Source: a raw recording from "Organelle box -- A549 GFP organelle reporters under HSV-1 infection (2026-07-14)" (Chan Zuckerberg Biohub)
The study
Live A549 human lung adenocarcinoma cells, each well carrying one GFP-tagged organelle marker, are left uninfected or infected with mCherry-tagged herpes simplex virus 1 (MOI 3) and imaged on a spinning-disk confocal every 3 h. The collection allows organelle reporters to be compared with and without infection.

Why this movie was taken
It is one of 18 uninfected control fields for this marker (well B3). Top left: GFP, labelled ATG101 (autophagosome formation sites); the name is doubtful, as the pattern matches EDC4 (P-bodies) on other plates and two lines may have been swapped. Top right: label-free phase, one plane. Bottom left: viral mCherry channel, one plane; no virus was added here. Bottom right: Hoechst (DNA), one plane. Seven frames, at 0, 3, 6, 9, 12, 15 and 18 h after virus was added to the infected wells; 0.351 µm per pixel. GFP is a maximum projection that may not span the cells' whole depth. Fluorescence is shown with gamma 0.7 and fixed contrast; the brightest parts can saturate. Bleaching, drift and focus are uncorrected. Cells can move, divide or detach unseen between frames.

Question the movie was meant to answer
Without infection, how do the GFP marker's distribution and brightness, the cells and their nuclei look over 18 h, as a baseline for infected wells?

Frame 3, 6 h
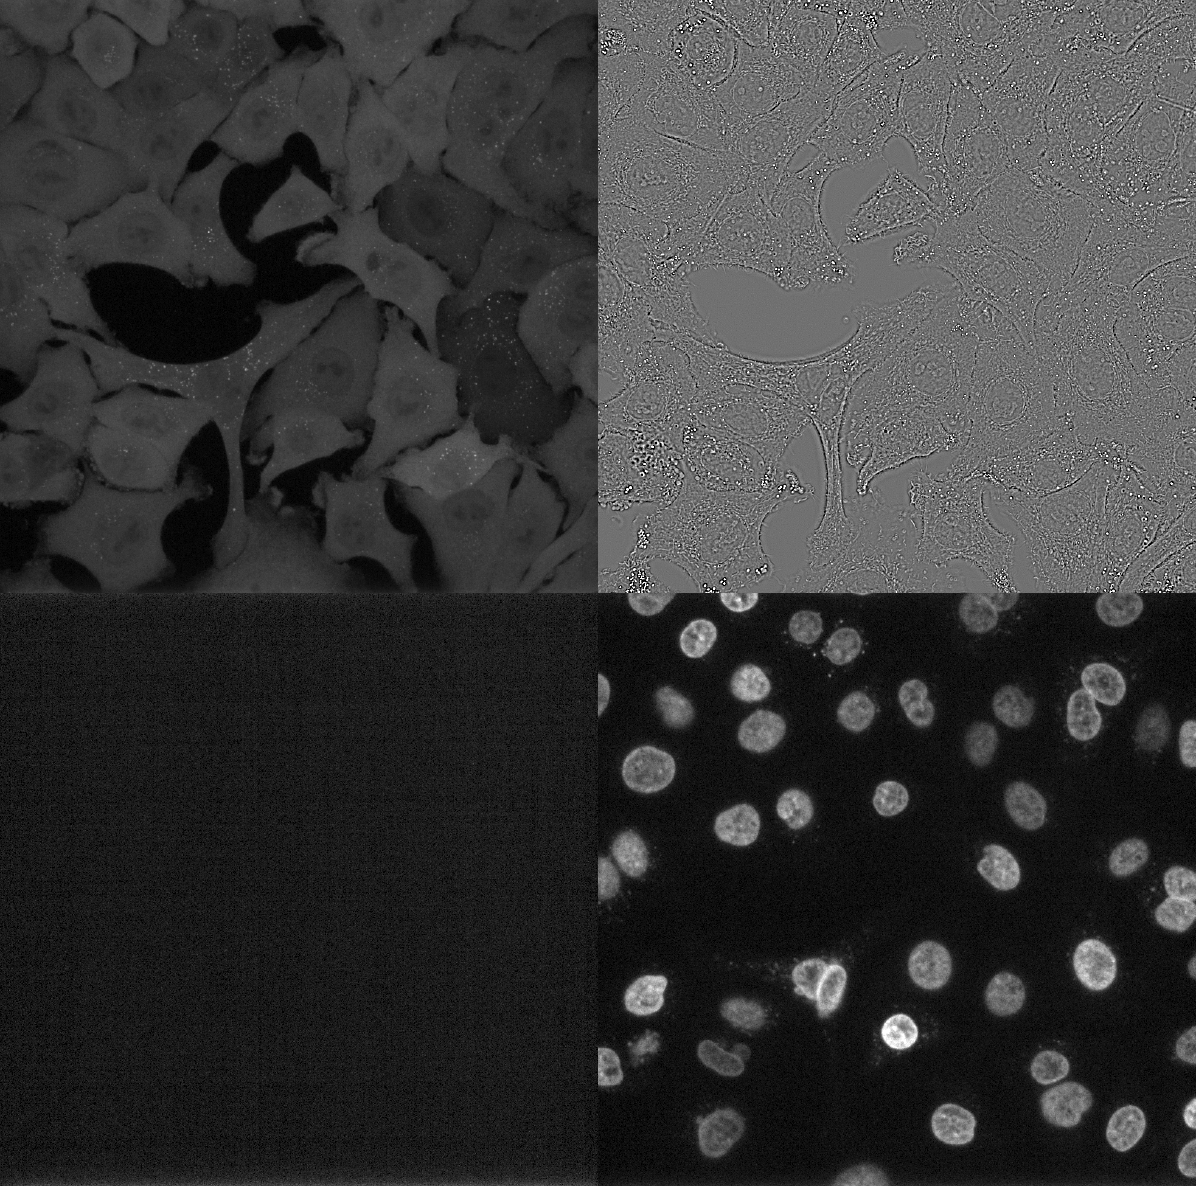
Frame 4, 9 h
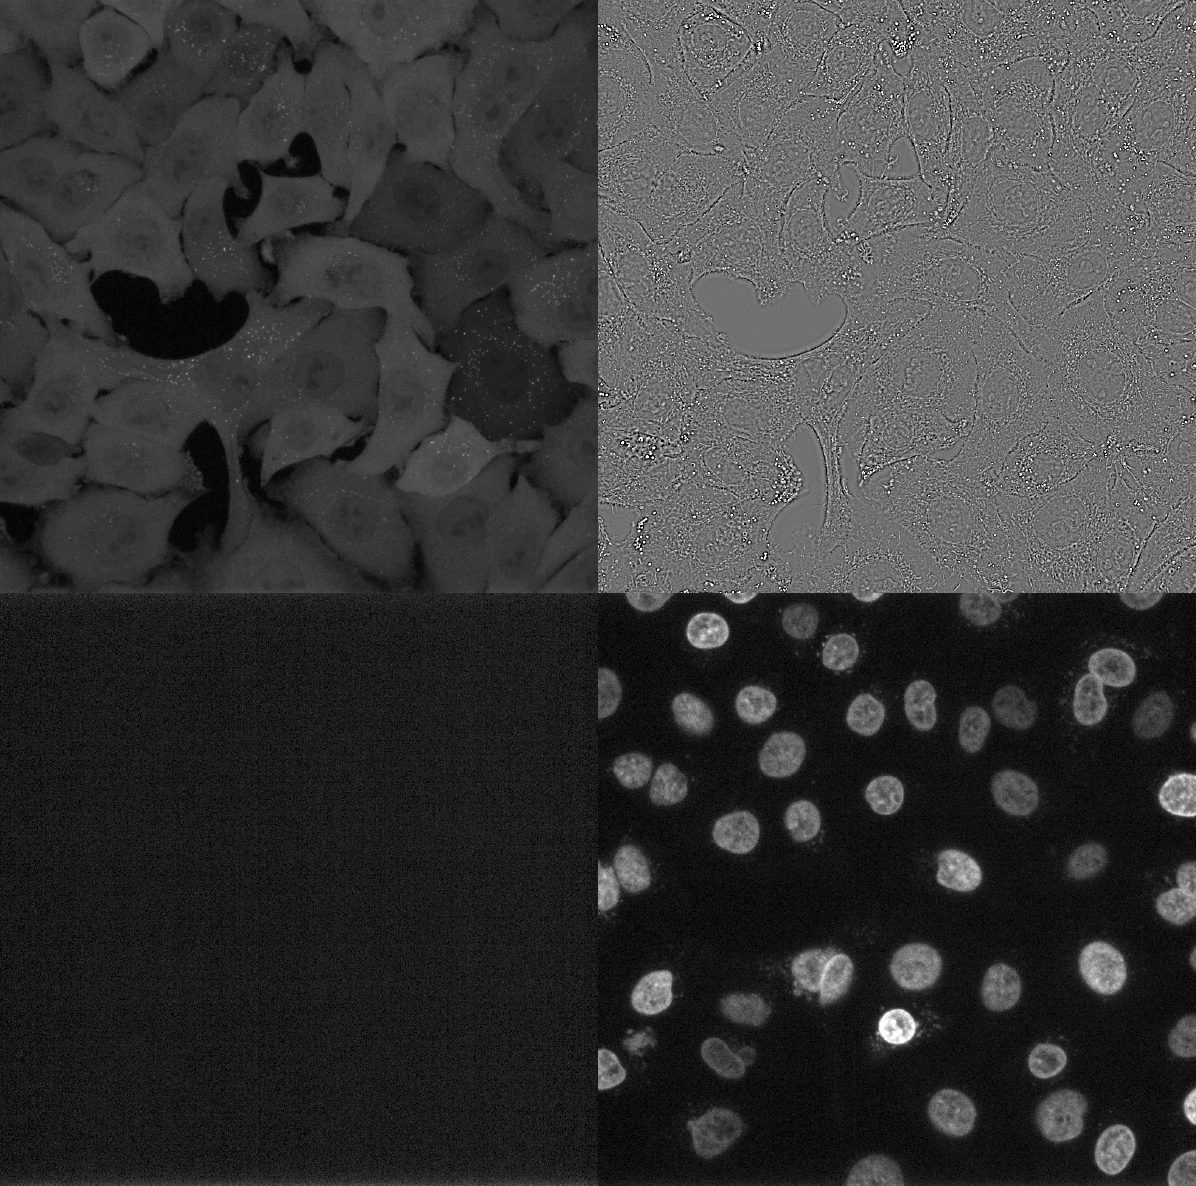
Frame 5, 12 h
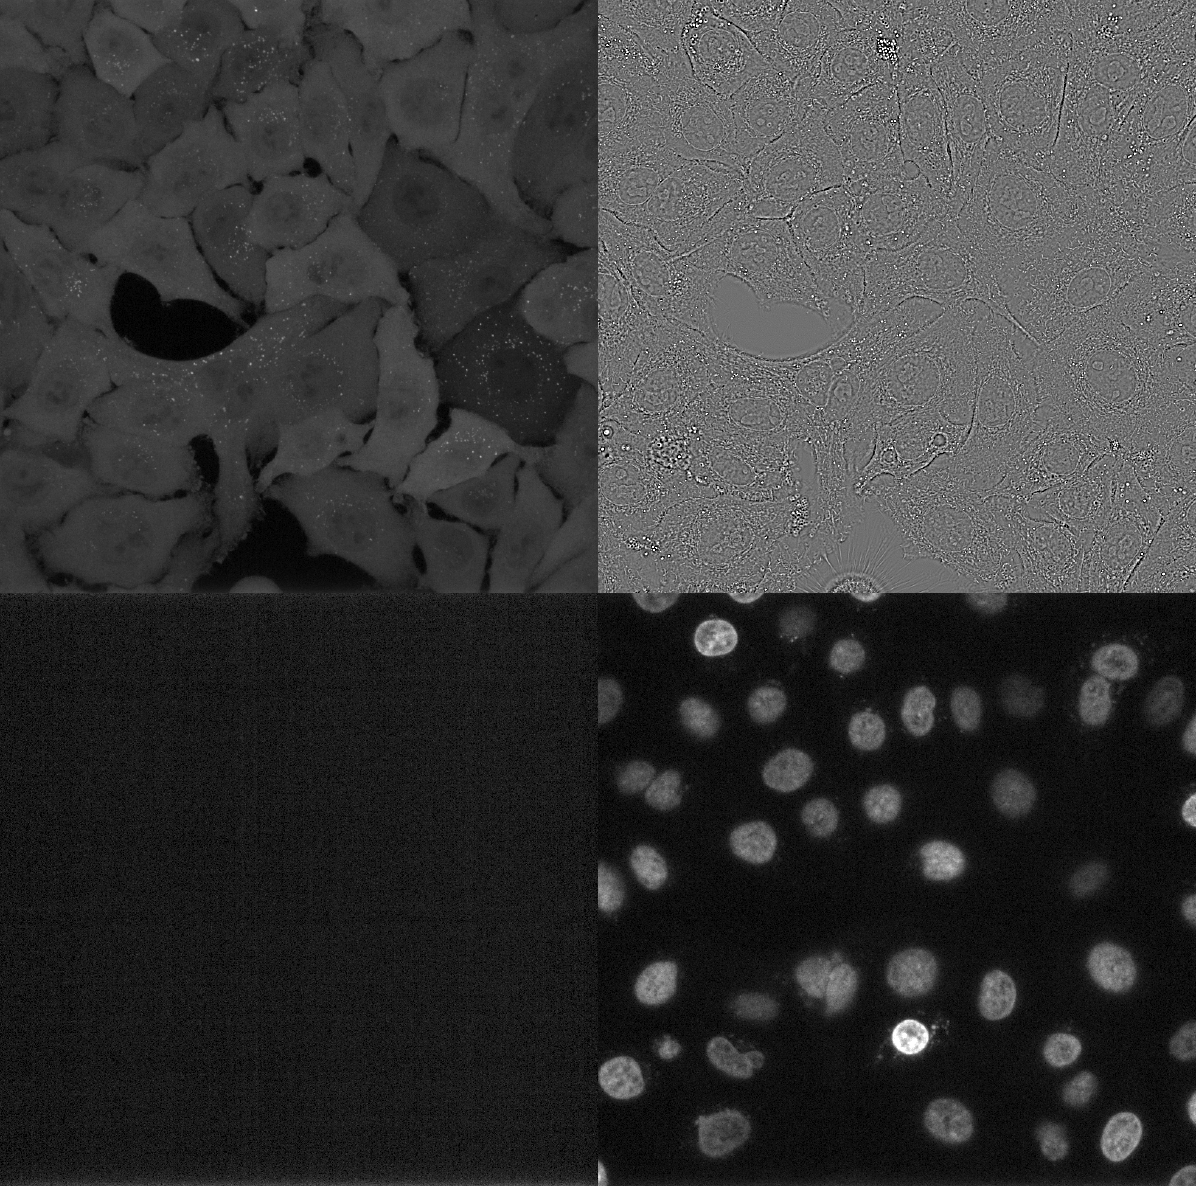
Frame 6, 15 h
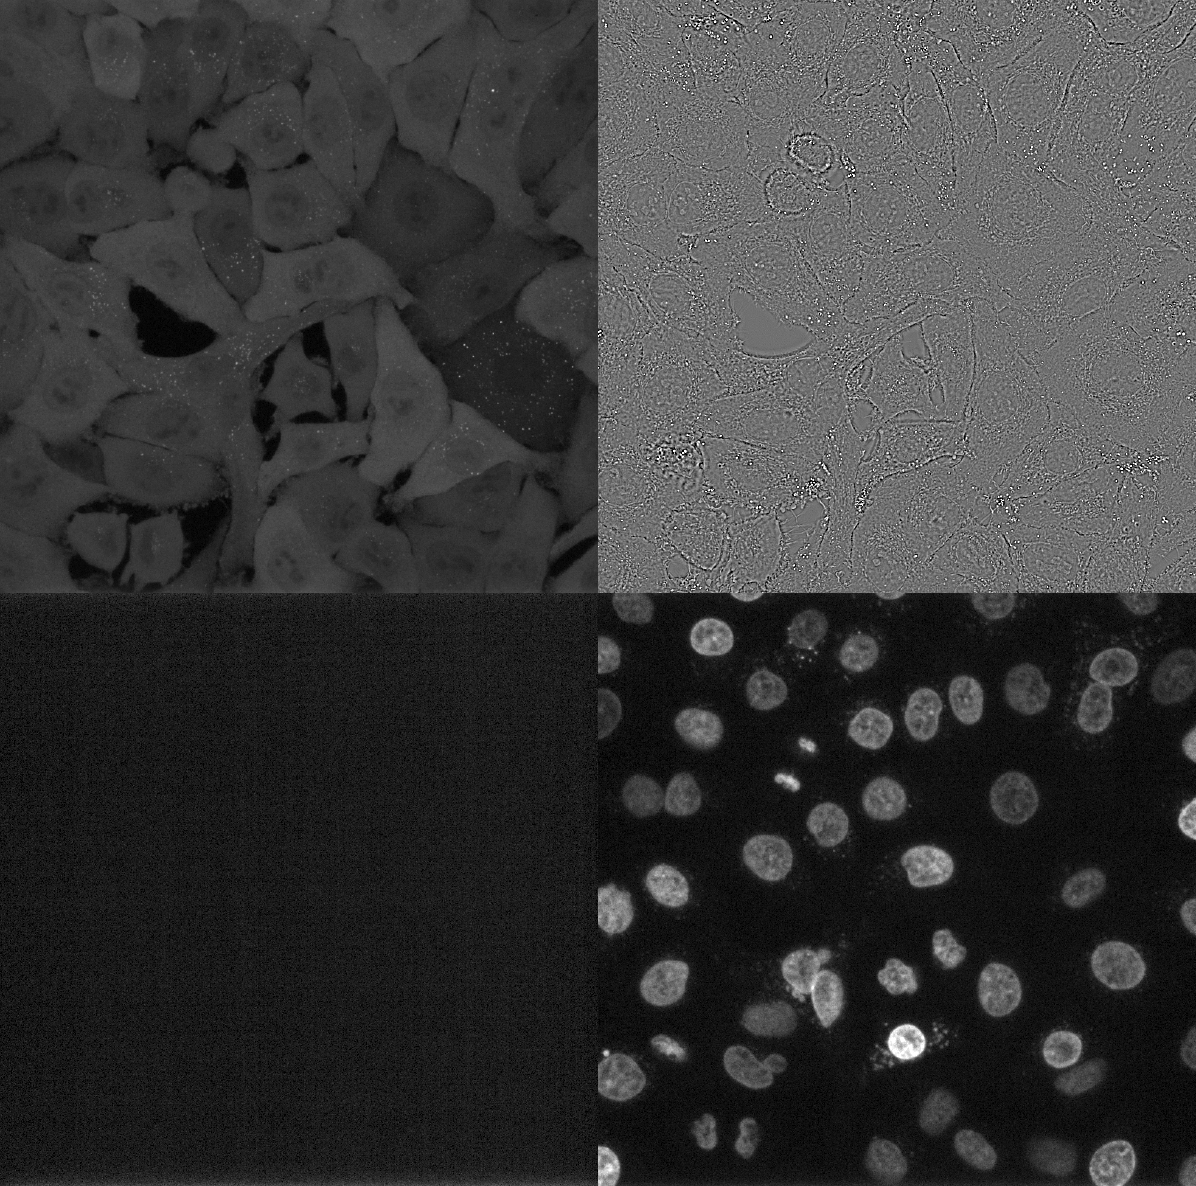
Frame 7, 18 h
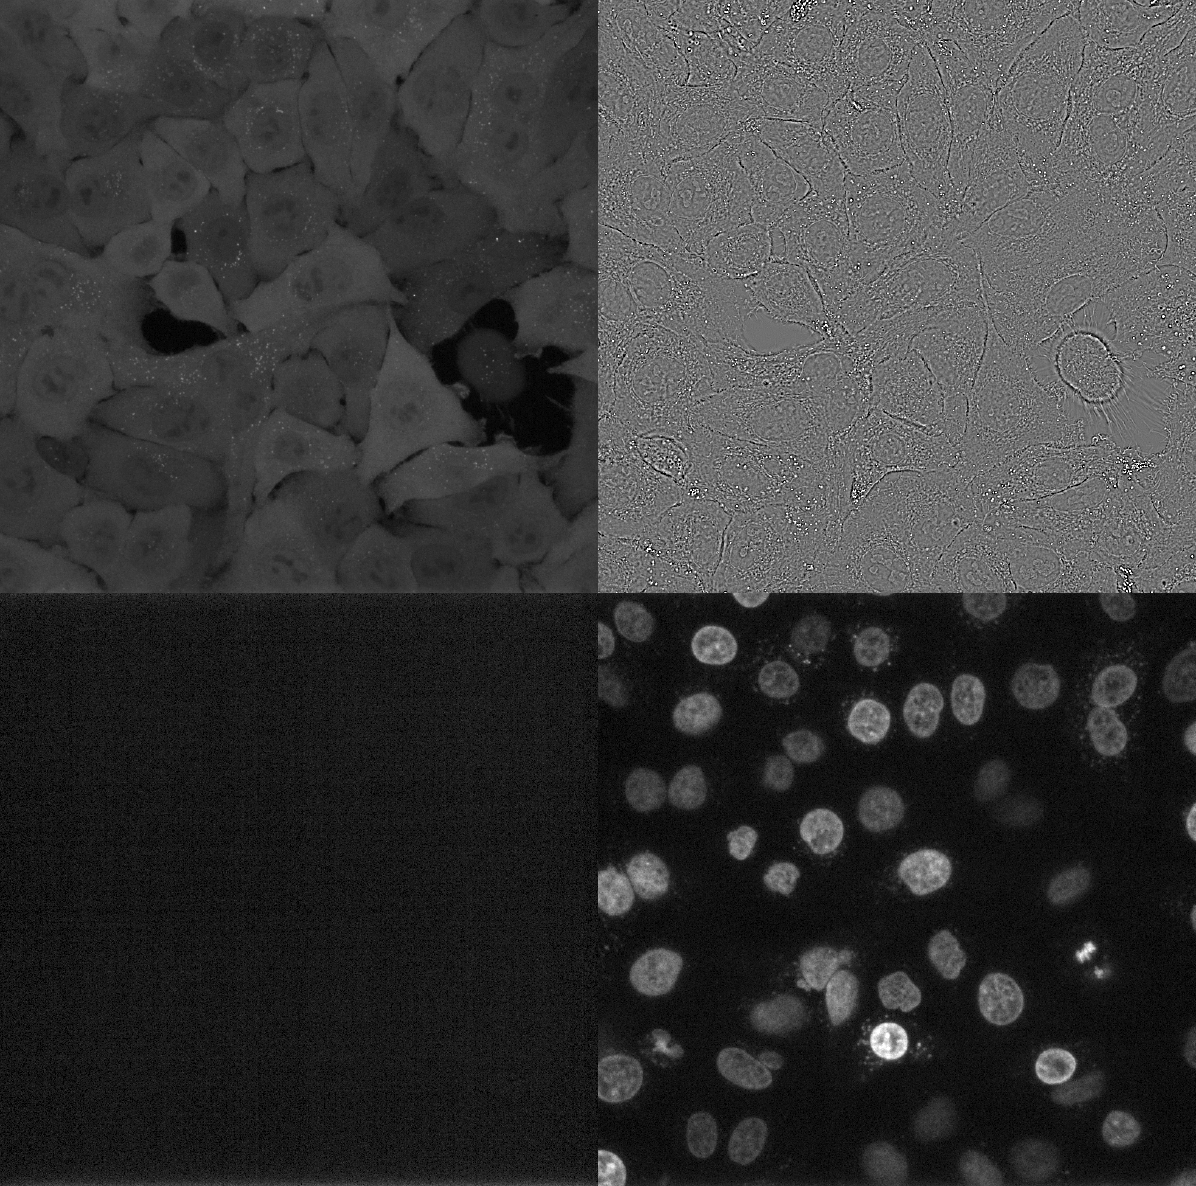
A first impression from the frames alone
Puncta collapse incompletely as the puncta-richest, GFP-dim cell enters mitosis. The notes record roughly fifty bright dots at 15 h and under ten at 18 h, when the cell has rounded and its chromatin is condensed. Two rounded cells with condensed chromatin at 0 h also kept bright dots. P-bodies are reported to disperse in mitosis and autophagosome formation is reported to be repressed then, so a resistant remnant fits neither full dispersal nor an unchanged structure. Inference: a core population may resist mitotic dissolution, or the cell may be caught partway. This cell has one of the weakest diffuse pools, so assembly is not simply set by the amount of tagged protein. Rounding and the limited projection depth could hide dots.

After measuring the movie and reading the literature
Spots fall as a cell rounds to divide
A GFP-dim lung cancer cell showing about 75 bright dots shows about 12 three hours later, when it has rounded up to divide; the rounded cell covers only a quarter of the area, so hidden dots could explain much of the drop, and the film cannot show whether the rest dissolved.

What dissolves and what is merely hidden cannot be separated in this film: the depth of the GFP projection is not recorded, and no full stacks, untagged cells or marker stain are available. Those tests come first for any mechanism.

What is seen is solid. A flat, GFP-dim cell had 75 dots at 15 h and 12 at 18 h, when it had rounded and its chromatin formed two compact masses, probably a tilted anaphase. Counts are higher than the reader gave, and outline changes matter little. Dots outside the cell did not decline over the same interval. That it is the puncta-richest cell was not tested.

The fall repeats. Six metaphases in two other control fields, each compared with itself 3 h earlier, all lost dots. Including the focal cell, seven mitotic cells went from 219 dots to 63. Surviving dots are common but uneven: at least 7 in 6 of 8 mitotic cells, 2 and 3 in the others. One high count is unreliable because of noise peaks beside a neighbour.

Projection could produce much of this. If only a thin slab is sampled, the smaller footprints predict 107.5 dots. Chromosomes cast a GFP shadow in 7 of 8 cells, suggesting limited depth. But geometry alone falls short: counts are 0.59 of that prediction, lower in 6 of 7 cells (p = 0.047), or 0.75 after allowing for field-wide change (p = 0.08). In the focal cell alone, 12 against 18.6 expected is not decisive (p = 0.09), though the brightest dots were lost in excess (3 against 10, p = 0.016). If the stack spans the whole cell, nearly all the loss is real. Steady diffuse GFP does not help, because dots held only about 5% of the signal. I favour a mixture.

The dots' identity is doubtful too. Their brightness does not follow diffuse GFP, and they far outnumber the P-bodies reported in U2OS, so GFP-independent granules remain possible, although Hoechst and mCherry show no companion signal.

Nearest in print is PMC3534667: P-bodies, including Hedls/EDC4, disperse fully in U2OS mitosis. PMC7138195 reports repressed ATG13 puncta. A fall in mitosis is therefore expected for either marker. Only the survivors could be new, and only if they are P-bodies. The resistant core is untested, and the claim reaches no further than eight uninfected A549 cells in three fields from two wells.

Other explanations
1. Dissolution explains most of the fall (about 30%). FOR: 0.59 of area expectation pooled; tallest dots lost in the focal cell; one metaphase with 2 dots left (A3_0, 15 h), another with 3. AGAINST: the focal cell's excess over geometry is not significant at three of four thresholds; B3_1 and one A3_0 falls (0-3 h) coincide with field-wide declines of 0.48x and 0.25x. The flat diffuse level is not evidence either way: dots held only 5.1% of the cell's signal at 15 h and 2.2% at 18 h, so their release would barely show.
2. Geometry alone (about 15%): evidence as above; the pooled excess loss counts against it.
The two also leave open what the dots are: GFP-independent granules or vesicles that pass through mitosis (about 30%, overlapping). FOR: spot height does not rise with diffuse GFP (rho -0.02 to -0.21) and dim regions hold as many; 75-95 dots against 3-9 P-bodies per cell in print; some dots in nearly GFP-free debris. AGAINST: no meaningful Hoechst or mCherry signal at dots (about 1 grey level or less, single planes). Debris contaminates the dim bins, and a saturating condensate could also be flat.
3. Caught partway versus resistant core: not separable at 3 h spacing. Plates or separated chromatin with at least 7 dots in 6 of 8 cells fit poorly with P-bodies being lost around nuclear envelope breakdown.
4. Focus loss, bleaching or death: under 5%.

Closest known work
Nearest: PMC3534667 (Aizer 2013, passages opened). Same: interphase dots lost in mitosis. Differs: U2OS; live GFP-Dcp1a every 6 min plus Hedls antibody (Hedls is EDC4, established knowledge); no P-bodies detectable in mitosis; 4-7 per interphase cell. Left as possibly new: dots retained in metaphase/anaphase, only if they are P-bodies.
PMC7138195 (Odle and Cook 2020, passages opened): ATG13/WIPI2 puncta show autophagy initiation repressed in mitosis; ATG13 puncta last about 3 min. ATG101 itself was not the marker in the passages read.
PMC7282624 (abstract only): CDK1 phosphorylates ULK1-ATG13.
PMC4356155 (review, passages opened): GW bodies most abundant in late S/G2.
Searches 14, 15, 21-23, 25, 26, 29 returned no report of EDC4 or ATG101 dots surviving metaphase in A549.

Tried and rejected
My first reading, that geometry is the main cause and this is an artefact: weakened, because 6 of 7 cells fall below the area expectation. Flat diffuse GFP as evidence against dissolution: withdrawn. One metaphase with density above its earlier frame: kept as unreliable, 18 spots but 11 negative peaks after removing a neighbour's corner; an intensity-based trim gave 7 and may also have cut the cluster. Attraction to chromosomes: clear in 2 of 8 (p = 0.003, 0.035), one of them the unreliable cell. Central position: significant in 5 of 8, possibly from rounding. Edge softness as depth gauge: rounded 0.8-2.3 um against flat 0.9-1.9 um, uninformative. Reader's counts of about 50 and under 10: too low.

